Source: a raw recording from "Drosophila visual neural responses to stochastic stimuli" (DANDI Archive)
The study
The authors image neurons of the motion-detection circuit in the optic lobe of living fruit flies by two-photon microscopy during visual stimulation. They manipulate single cell types to ask how the timing of excitatory and inhibitory inputs sets the speed tuning of the direction-selective cells T4 (light edges) and T5 (dark edges).

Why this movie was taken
It is one recording of many, across manipulated flies and genetic controls, and was not chosen for what it shows. This female fly (T4T5_GC6f_Mi4_TNT) has tetanus toxin in Mi4, an inhibitory input to T4, to block its synaptic output. T4 and T5 express GCaMP6f, which brightens as calcium rises (excitation 930 nm). Left: fluorescence, fixed contrast. Right: dF/F against each pixel's 25th percentile in the clip, -55.1% (black) to +635.3% (white). It covers the first 780 of 12762 raw frames, 4 averaged per frame (about 0.31 s), 0 to 59.69 s, assuming 13 Hz (the series header says 3 Hz). Smoothed by 1 px; apparently already motion-corrected, so black margins and jumps may occur; bleaching uncorrected. Stripes or uniform flicker are probably stray stimulus light. Stimulus identity and times, scale and orientation are not recorded; no structures are labelled.

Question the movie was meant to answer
Does calcium in T4 and T5 change during the clip in a fly with Mi4 output blocked, and if so, where and when?

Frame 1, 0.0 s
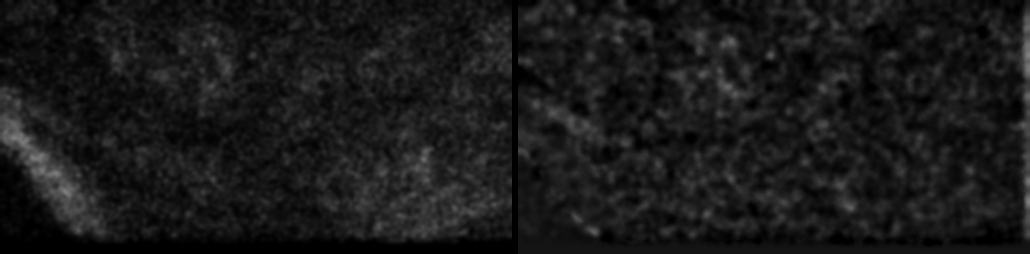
T4 and T5 are the first direction-selective neurons of the fly's motion pathway: T4 dendrites in the medulla compare light-edge signals from neighbouring points in visual space, T5 dendrites in the lobula do so for dark edges, and both send axons to the four direction-tuned layers of the lobula plate. From other work, T4 combines excitation from Mi1 and Tm3 with inhibition from Mi4, CT1 and C3 on one side of its dendrite and from Mi9 on the other, and the relative timing of these inputs helps set preferred direction and speed. Here tetanus toxin should stop Mi4 from releasing transmitter by cleaving synaptobrevin, so the experiment asks how T4 responds without that delayed inhibition. T5 does not rely on Mi4, which makes it a useful internal comparison, although GCaMP6f labels both types and cannot separate them by itself.

At the start the T4/T5 processes appear close to resting calcium. Fluorescence is strongest in an oblique band at one edge of the tissue and weaker in diffuse neuropil elsewhere, probably reflecting how densely labelled processes are packed as well as resting calcium. The dF/F map shows only low, scattered grain with no coherent active group; the bright strip along its margin is probably a registration edge. Which neuropil the band belongs to cannot be told yet.

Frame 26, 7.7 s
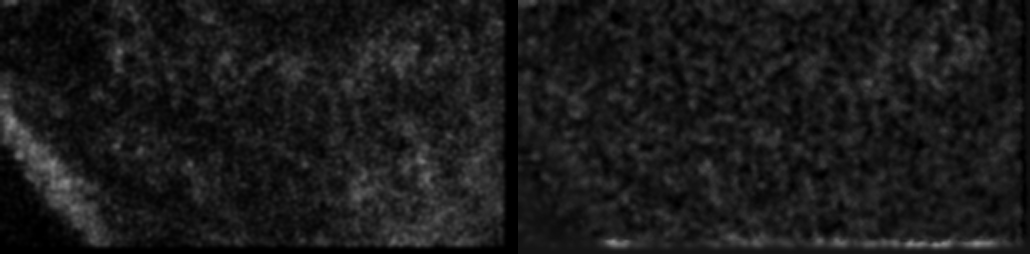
The T4/T5 population settles near baseline calcium after one brief shared rise at the very start of the clip. At 0.3 to 0.6 s the band, thin processes beside it and the diffuse neuropil all brighten in raw fluorescence, by about 30% on average, and are back by about 1.5 s, while the dark area outside the tissue does not brighten. The cells could be responding to the start of scanning or to an earlier stimulus, but the tissue also shifts in this first step, so a change of focus may account for part of it.

After that the band holds about the same fluorescence and most of the dF/F map is fine grain. The one local candidate is a small elongated patch in the diffuse neuropil far from the band, which brightens near 6.5 s and is a faint, spread-out patch by 7.7 s. It could be a few neighbouring processes briefly admitting calcium, but the tissue moves at that moment too. The bright line along the lower border comes from registration.

In other recordings T4 and T5 are quiet until an edge moves in their preferred direction, so this low activity probably means weak drive. It gives no sign that losing Mi4 release leaves T4 tonically active, perhaps because CT1, C3 and Mi9 still inhibit it, although unknown stimulus timing limits that inference.

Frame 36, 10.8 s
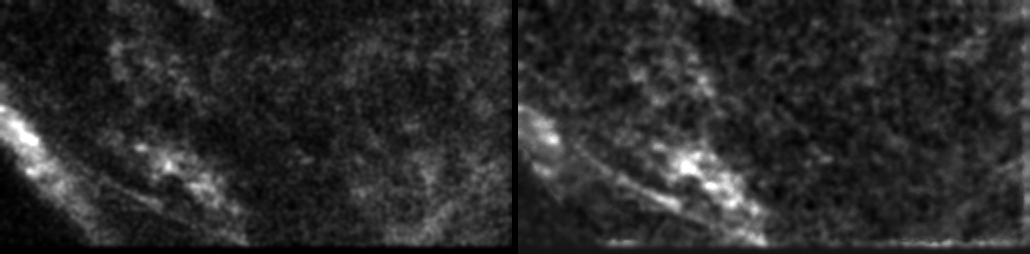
T4/T5 calcium now rises locally in two places, one after the other. The patch far from the band strengthens from 8.3 s, peaks as a compact cluster at about 9.5 to 9.8 s, is still bright at 10.2 s and largely gone by 10.8 s. A hooked process in the neuropil beside it also brightens from 8.9 to about 10.2 s. The band holds its position throughout, which favours a real response. From 10.5 s, as the far patch fades, bright clustered processes light beside the band along with a thin neurite-like line, and by 10.8 s one end of the band itself is more than twice its resting brightness.

T4 and T5 are arranged retinotopically, so this sequence could be a moving edge driving successive columns, or different subtypes responding in turn. The label cannot say whether T4, T5 or both are active. New faint strands appear elsewhere at 10.8 s, so a change of focal plane may contribute, although the band's outer edge has not moved sideways. Without a control, neither event reveals an effect of Mi4 block.

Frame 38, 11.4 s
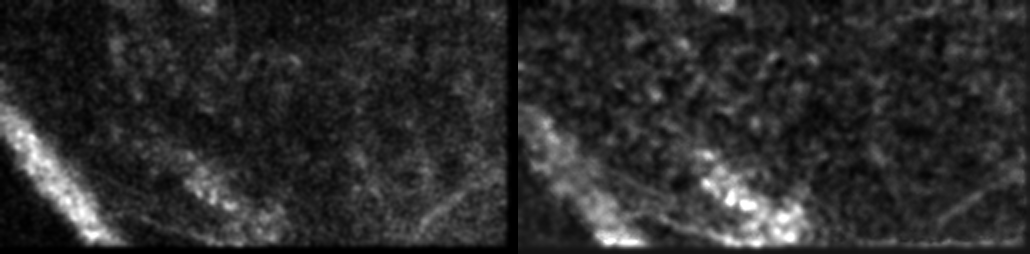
T4/T5 processes in the cluster beside the band pass through a sharp calcium peak. They fuse into one solid active group at 11.1 s, beyond the top of the dF/F scale, then break into separate bright spots by 11.4 s. The end that lit first dims first, while activity persists and extends farther along the cluster. The band's activity travels too: its first active end peaks at 11.1 s and is falling by 11.4 s, when the previously dim opposite end is at its brightest in raw fluorescence.

Parallel progress in two places suggests that a moving stimulus is recruiting successive retinotopic columns in two neuropils or layers, though this is a guess. The fall within 0.3 s is quick but plausible for GCaMP6f after a brief input.

The band's outer edge stays in place while its activity moves along it, so sideways displacement does not explain the advance. A strand far from the band sharpens, so focus may change a little. The thin line noted at 10.8 s wavers in outline but remains brighter than before, so calcium entering that neurite is plausible.

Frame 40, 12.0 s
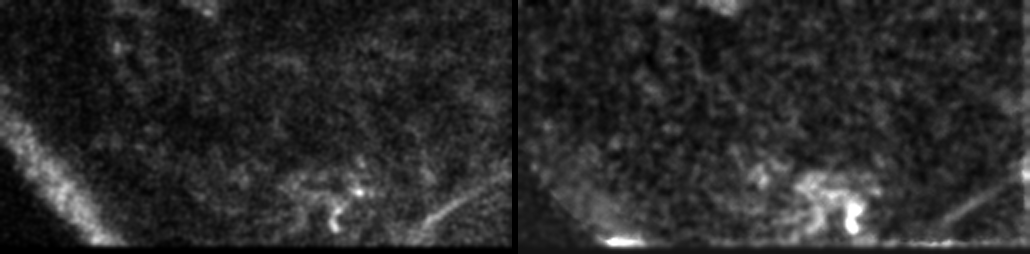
T4/T5 activity moves on again. The processes that peaked near the band lose most of their calcium signal by 11.7 s, leaving a weaker, diffuse cluster, and by 12.0 s a sharply outlined, branching group lights up farther from the band. Its hooked processes also stand out in raw fluorescence, so this is not just a product of the dF/F baseline. They could be the arbors of one or a few strongly driven cells.

The continued advance fits successive retinotopic columns being recruited, but the abrupt change from diffuse signal to crisp branches within one averaged frame could also mean that different processes came into focus.

The band dims in the order in which it lit: by 11.7 s its first active end has lost most of its rise while the opposite end is still bright in raw fluorescence, and by 12.0 s all of it is falling. The bright dF/F spot at the image border is unreliable, but the raw signal supports a front that has passed along the band. Decay after Mi4 block still cannot be judged, because the same processes are not clearly followed.

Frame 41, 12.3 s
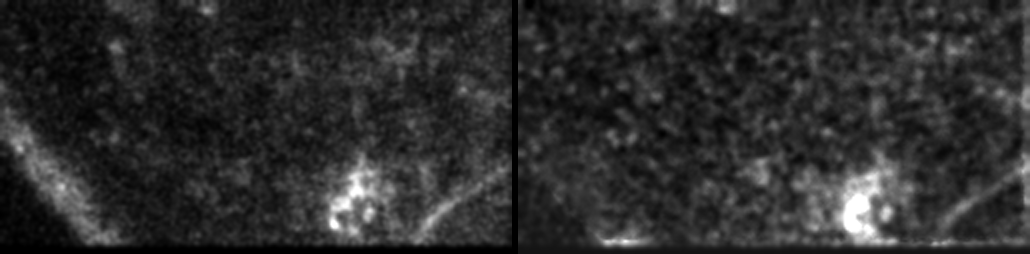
T4/T5 calcium shifts once more away from the band and concentrates. The branches nearest the band lose most of their signal within one averaged frame, while the site of the bright hook stays active, broadens beyond the top of the dF/F scale and gains active neighbours on its far side. In raw fluorescence this group is now a small ring of bright spots around a dim centre, perhaps varicosities or arbor segments of a few neighbouring cells.

The trailing side fading as the leading side rises repeats the order seen since 10.8 s, so successive recruitment of retinotopic columns by a moving edge becomes more likely. The strand beyond the cluster moves only slightly, so gross displacement cannot explain the whole advance, although a focus change could still have reshaped the branches. The band's signal has fallen below half of its peak along its whole length, as expected once its own front has run to the end in view. Whether these are T4 or T5 processes remains open, as does any effect of silencing Mi4.

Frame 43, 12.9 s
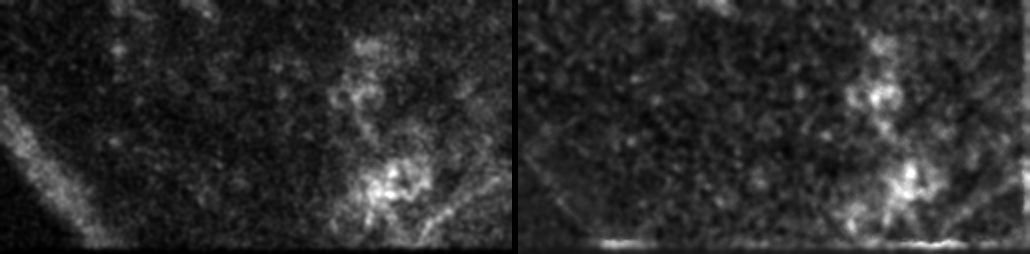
T4/T5 activity continues away from the band and now also appears at a second site. The processes that were saturated at 12.3 s split into two spots by 12.6 s and are weak by 12.9 s. Over the same time, a star-shaped set of branches lights on their far side, then becomes a broader, less crisp arbor extending slightly farther. Meanwhile, a separate cluster deeper in the diffuse neuropil is faint at 12.6 s and clear in both panels by 12.9 s, with a short chain of processes reaching toward the first group.

The two groups sit roughly side by side across the direction of advance, so a long moving edge could be driving a row of retinotopic columns, with the second group responding slightly later. They could equally be branches in different layers, or cells driven by separate stimulus features. The far strand blurs and resharpens without moving much, so focus probably contributes to the changing branch shapes. The band shows no matching calcium rise, and the labelling still cannot separate T4 from T5.

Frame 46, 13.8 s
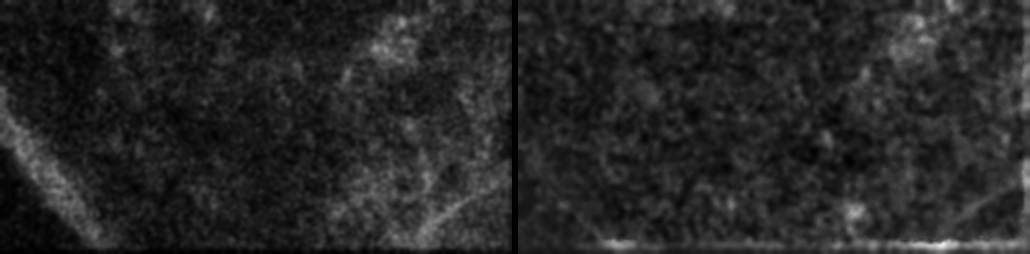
T4/T5 calcium is falling back toward baseline, ending the wave that began beside the band. The star-shaped arbor loses most of its signal between 12.9 and 13.2 s and is close to the surrounding grain by 13.5 s. No comparably strong group lights beyond it, so recruitment appears to stop here, perhaps because the edge has passed or left the receptive fields in view.

The deeper group fades where it first lit, while a weaker, diffuse patch appears on its side away from the band by 13.2 s and lasts, dimmer, to 13.8 s. This longer-lasting activity supports a later response there. One small spot near the tissue border also persists.

The band and far strand hold their positions, making calcium clearance more likely than sideways displacement, although focus could still contribute. The quick fall suits GCaMP6f after input ends, and argues against prolonged activity in these processes. The dark area outside the tissue has brightened gradually since about 8 s and stays bright now that the arbors have faded, which looks like stray light from a brightening screen. If so, a light edge probably drove this wave, and T4, whose light-edge selectivity is well established [PMC5582866], is the likelier source; the label alone cannot confirm it.

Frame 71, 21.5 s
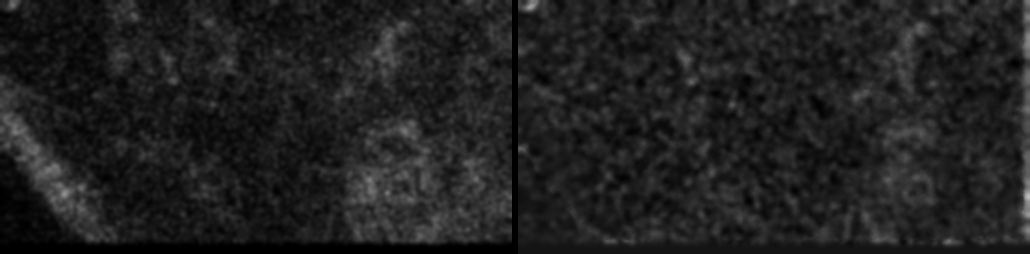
T4/T5 calcium ends this interval low, after a slow tail of the earlier wave and one brief new response. The diffuse patch in the deeper neuropil outlasts the wave but does not simply decay: it is ring-shaped at 15.1 s, brightens again near 15.7 s together with the neuropil where the wave ended, is a weak chain of active processes by 16.3 s, and has largely faded by 17.8 s. Continued weak input is therefore likelier than slow calcium clearance alone.

From about 18 s a small cluster between the band and that neuropil builds up, peaking at 19.1 s together with a separate hooked process. Both are much weaker by 20.3 s, and by 21.5 s little coherent activity remains. Such a small, short response suggests that a few cells received local drive, rather than that another broad wave began.

The far strand disappears, returns and disappears again, and the band shifts slightly at 19.1 s, so refocusing probably shapes some of these outlines. The dark area outside the tissue stays brighter than before the wave, so the screen is probably still light, and most of the tissue is raised only by that amount. The two regions farthest from the band are raised further, a weak prolonged elevation there that may be calcium or focus. It cannot be tied to losing Mi4 output without comparison.

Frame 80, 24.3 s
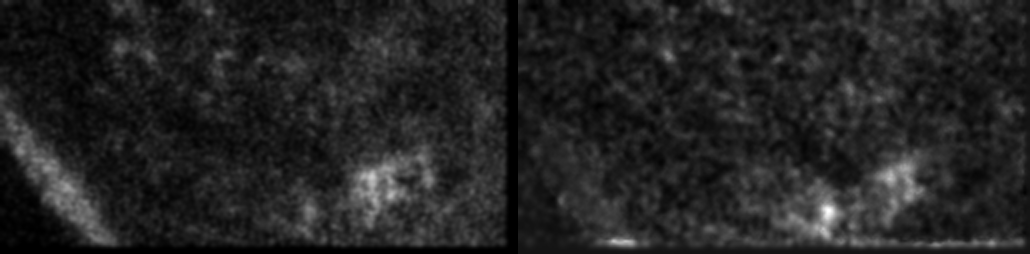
T4/T5 calcium rises in a new sequence after the quiet at 21.5 s. A branched process in the far neuropil, where the diffuse patch lingered after the first wave, brightens sharply at 22.2 to 22.5 s and fades by 23.4 s. As it falls, small processes light beside the band, first one at 22.5 s, then a chain roughly parallel to it at 22.8 s, which extends away from the band by 23.4 s. These dim by 24.0 s as a diffuse patch rises farther along, and at 24.3 s activity concentrates into a compact spot and a broader group, the latter where the first wave ended. Both are visible in raw fluorescence.

This far-to-band-to-far order resembles that of roughly 9 to 13 s, though the first wave near the band was much stronger. The band itself rises only weakly, its activity again shifting from the end that lit first in that wave toward the other. A repeated edge in the same direction recruiting retinotopic columns in turn is probable.

This time the area outside the tissue is dimming, as if the screen were darkening. A dark edge, and therefore mainly T5, which responds selectively to dark edges [PMC5582866], would explain the weaker drive near the band. This is inferred from stray light, not from the label, and any T4-specific effect of Mi4 block remains unresolved.

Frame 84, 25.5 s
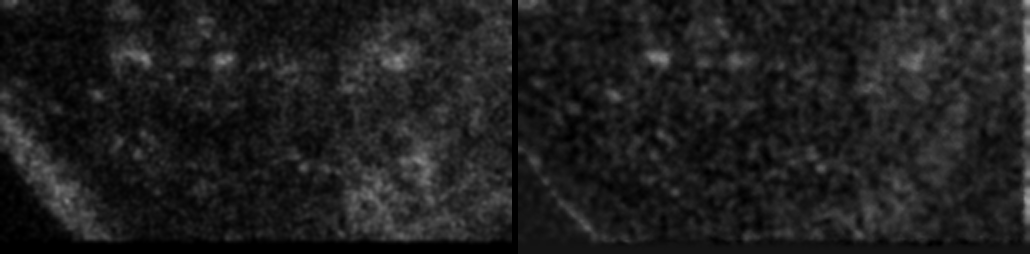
T4/T5 calcium completes a brief, advancing response in the neuropil where the first wave also ended. The compact spot lit at 24.3 s gives way by 24.6 s to an elongated group, brightest at its end nearest the band. By 24.9 s that end has dimmed while the opposite end is the brightest part in raw fluorescence, and by 25.2 s only a weak, diffuse signal remains. The band barely moves until then, so calcium falling after brief input explains the decay better than displacement does. This near-to-far order again suggests a moving edge recruiting neighbouring retinotopic columns, probably arbors in a single layer that also served the first wave.

A second, fainter set of processes, farther to one side, appears at 24.6 s and forms a thin hook by 25.2 s. At 25.5 s the tissue jumps, so the final loss of the group, and the brighter spots elsewhere, may be partly movement or refocusing. The area outside the tissue keeps dimming, which still favours a dark edge and T5. If so, the prompt decay describes cells that do not depend on Mi4.

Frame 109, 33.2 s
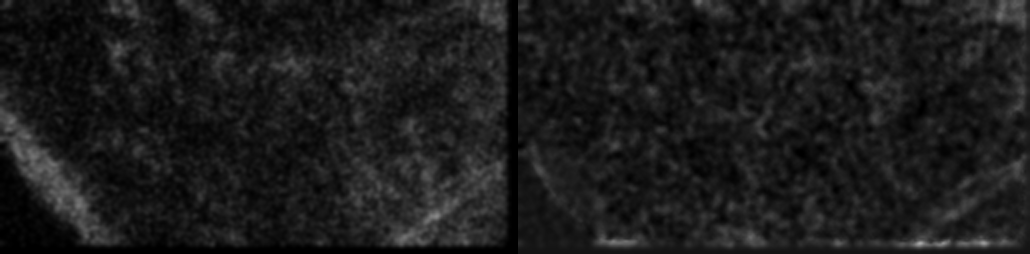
T4/T5 cells give weak local calcium responses here and then return to quiet. After 25.5 s activity in the far neuropil shifts outward: a patch on its outer side, toward the tissue edge, is active from 25.8 to 27.4 s, and a narrow process still farther out is visible by 28.9 s. This looks like the faint end of the sequence that has just crossed the field, reaching the last columns in view.

A small cluster between the band and the far neuropil, already weakly lit at 26.8 s, becomes branched and brightest near 29.5 s in both panels. By 30.8 s it is weaker and a short process beside the band, first seen at 29.8 s, is lit; by 32.0 s nearly all of this has faded. Brief drive to a few cells is probable, as at 19.1 s, with no clear order of recruitment between these two.

At 33.2 s the far strand is back while most neuropil is quiet, and it comes and goes as the tissue shifts. The area outside the tissue is dark from about 27 s, so the screen has probably stayed dark, and the population now sits at its lowest level since the first wave. Its baseline activity therefore does not stay raised after edges pass.

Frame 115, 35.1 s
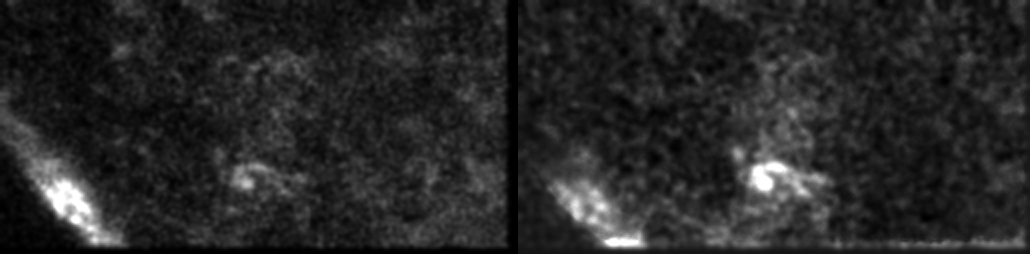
T4/T5 cells now produce the clearest travelling calcium wave so far, and it runs toward the band, opposite to the wave of 10.8 to 13 s. A compact group in the far neuropil lights at 33.5 s and broadens by 33.8 s. Activity then advances over successive frames as a diffuse patch, with the first site fading behind it. By 34.8 s a sharp process lies at its leading side, and by 35.1 s a hooked arbor nearer the band is saturated in dF/F. The band and far strand hold nearly still until 34.8 s, so displacement cannot explain this advance.

An edge moving the opposite way across the retinotopic columns is probable, perhaps driving a different directional subtype. One end of the band also begins to brighten at 34.8 s and rises nearly fourfold by 35.1 s; it is the end that lit last in the first wave, so the band too responds in reversed order. The strand vanishes then, so refocusing may contribute.

The area outside the tissue has been brightening since about 33 s, as in the first wave, which again suggests a light edge and T4. If T4 is the source, it still gives strong, brief, travelling responses with Mi4 release blocked, though whether they differ from normal cannot be told here.

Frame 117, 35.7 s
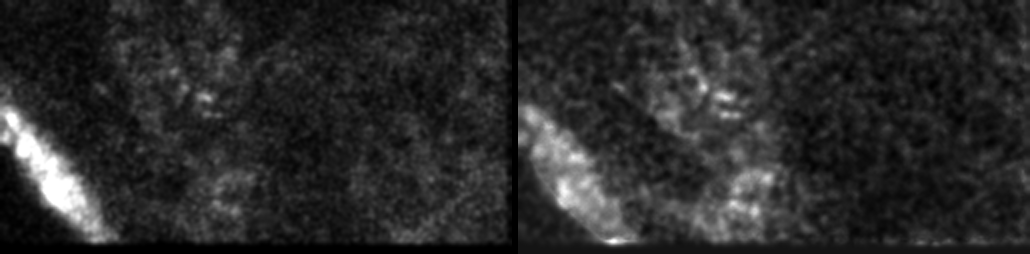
T4/T5 calcium spreads into a wider front across the neuropil, and the band joins strongly. At 35.4 s the hooked arbor is still beyond the top of the dF/F scale, but compact. A second group with curved branches lights beside it, across the direction of travel, and a weaker chain appears between the hook and the band. By 35.7 s the hook has faded to a diffuse cluster and the chain has weakened, while the second group is reduced to short streaks with a diffuse patch on its band side. A long edge reaching a row of retinotopic columns probably explains this, as suggested at 12.9 s.

The band's activity runs along its length from the end that lit at 35.1 s: the middle is strong by 35.4 s and the opposite end by 35.7 s, while its outer edge stays in place. Calcium rising in successive retinotopic columns explains this better than refocusing, and the direction is the reverse of the band's front at 10.8 to 11.7 s. Its processes may be another compartment of the same cells. The far strand faintly returns at 35.7 s, so focus could still contribute to the hook's abrupt loss. The label still cannot distinguish T4 from T5.

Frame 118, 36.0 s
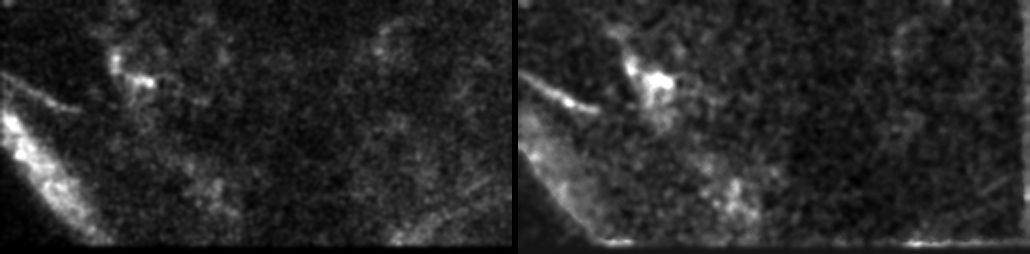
T4/T5 activity takes another step toward the band, continuing the wave that began in the far neuropil. The streaks left where the hook and its neighbours had been fade by 36.0 s, and a branched group on their band side, only diffusely active at 35.7 s, now saturates dF/F and stands out in raw fluorescence. The second group across the direction of travel is still active but patchier and weaker. This supports a moving edge recruiting successive retinotopic columns, with the trailing processes again losing calcium signal quickly.

The band behaves in the same way: the end that lit first loses about half its rise in this step, while the end that lit last hardly changes. A thin, beaded neurite also appears between the band and the branched group, having begun to brighten at 35.7 s. It arrives as the band shifts and the far strand sharpens, so it may have come into focus, but its place and timing, beside the newly active arbor, also fit calcium entering the neurite of a responding cell. The new branches may be sharpened by refocusing. The label cannot separate T4 from T5, so no effect of Mi4 block can be assigned.

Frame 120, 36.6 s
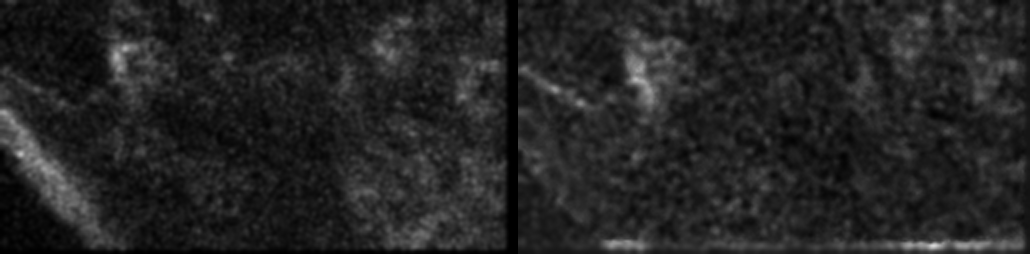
T4/T5 calcium now falls, and the wave that travelled toward the band appears to end. The branched group that saturated at 36.0 s is a weaker, forked arbor by 36.3 s. By 36.6 s its far prong has faded into a diffuse patch, leaving the band-side stem brightest. That order matches the direction of travel, as if the last cells reached by a moving edge were the last to lose calcium, and no new group lights nearer the band. The second group fades to a faint trace by 36.3 s and is lost in the grain by 36.6 s, while the band approaches its baseline, its last-lit end staying the brightest.

The thin neurite is brightest at 36.3 s although the band has shifted, then breaks into weak beads as the arbor beside it fades. Rising and falling with that arbor over several frames makes calcium a likelier cause than focus alone. The far strand vanishes, so refocusing may exaggerate the decline, and faint patches appear in the far neuropil. The quick fall again argues against prolonged activity. The area outside the tissue remains bright, as if the screen has stayed light, so the falling cells are probably T4.

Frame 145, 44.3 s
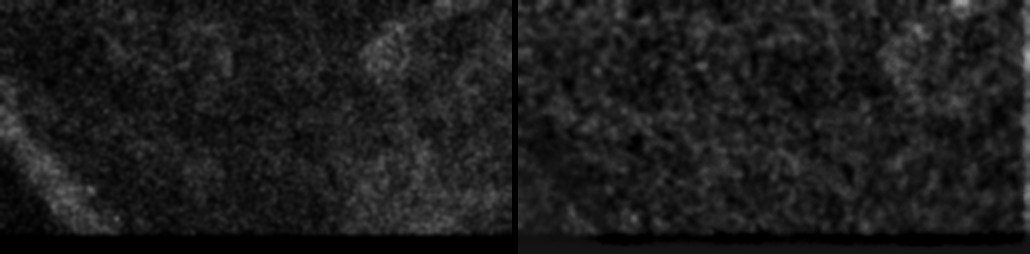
T4/T5 calcium makes one strong local response in the far neuropil, then only weak ones. The forked arbor near the band is back at baseline by 37.8 s. A compact group far from the band, which has been building since the faint patches of 36.6 s, peaks at about 37.5 to 38.2 s in both panels, with a fainter extension toward the tissue edge. By 39.1 s only that outer part is clearly active. The first site is weakly active again from 40.0 to 41.2 s and at 42.5 to 42.8 s. Repeated brief drive to a few neighbouring columns is probable, but no wave crosses toward the band.

A slender process running from the far group into the neighbouring neuropil is visible in raw fluorescence at 37.2 to 38.5 s and again at 42.5 to 43.1 s, with little dF/F, so it is probably steadily labelled and moves in and out of focus. The tissue shifts at 42.5 and 44.3 s, so the weaker late patches may be partly movement.

The area outside the tissue stays bright, so the screen is probably still light, and most of the tissue is raised by about that amount only. The population therefore shows no sustained activity under steady light, whichever cells are involved.

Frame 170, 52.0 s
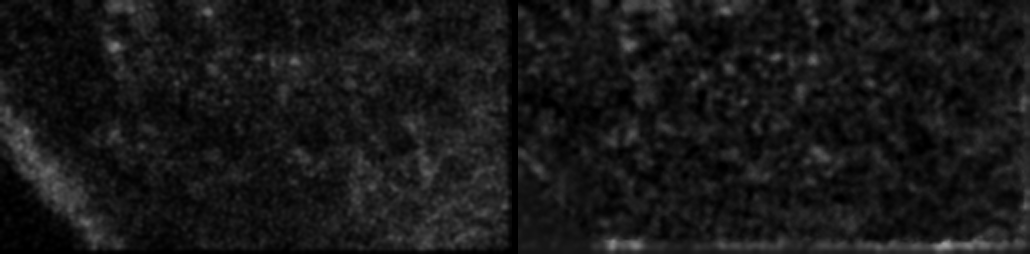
T4/T5 calcium makes a second complete far-to-band wave, then returns to baseline. After quiet at 45.5 s, a branched arbor far from the band brightens at 46.8 s. At 47.1 s a cluster of bright spots on its band side is strongest, at 47.4 s two curved rows are active, one still nearer the band, and by 47.7 to 48.0 s short bright processes lie close to it. The last stage is a curved arbor facing the band, with a second small group beside it, brightest at 48.3 to 48.6 s in both panels. It is weak by 48.9 s and almost gone by 49.5 s. This step-by-step order resembles 33.5 to 36.6 s, so another edge moving that way is probable.

The band rises only modestly, peaking near 47.4 s at less than a third of its rise in that earlier wave, with activity again passing toward the end that lit last then. A thin neurite links the near group toward the band at 48.0 s, much fainter than at 36.3 s. The scattered spots at 52.0 s coincide with a tissue shift and are not convincing activity.

The area outside the tissue dims from about 46 to 51 s, as if a dark edge were crossing. That would make this mainly a T5 response, in cells that do not depend on Mi4.

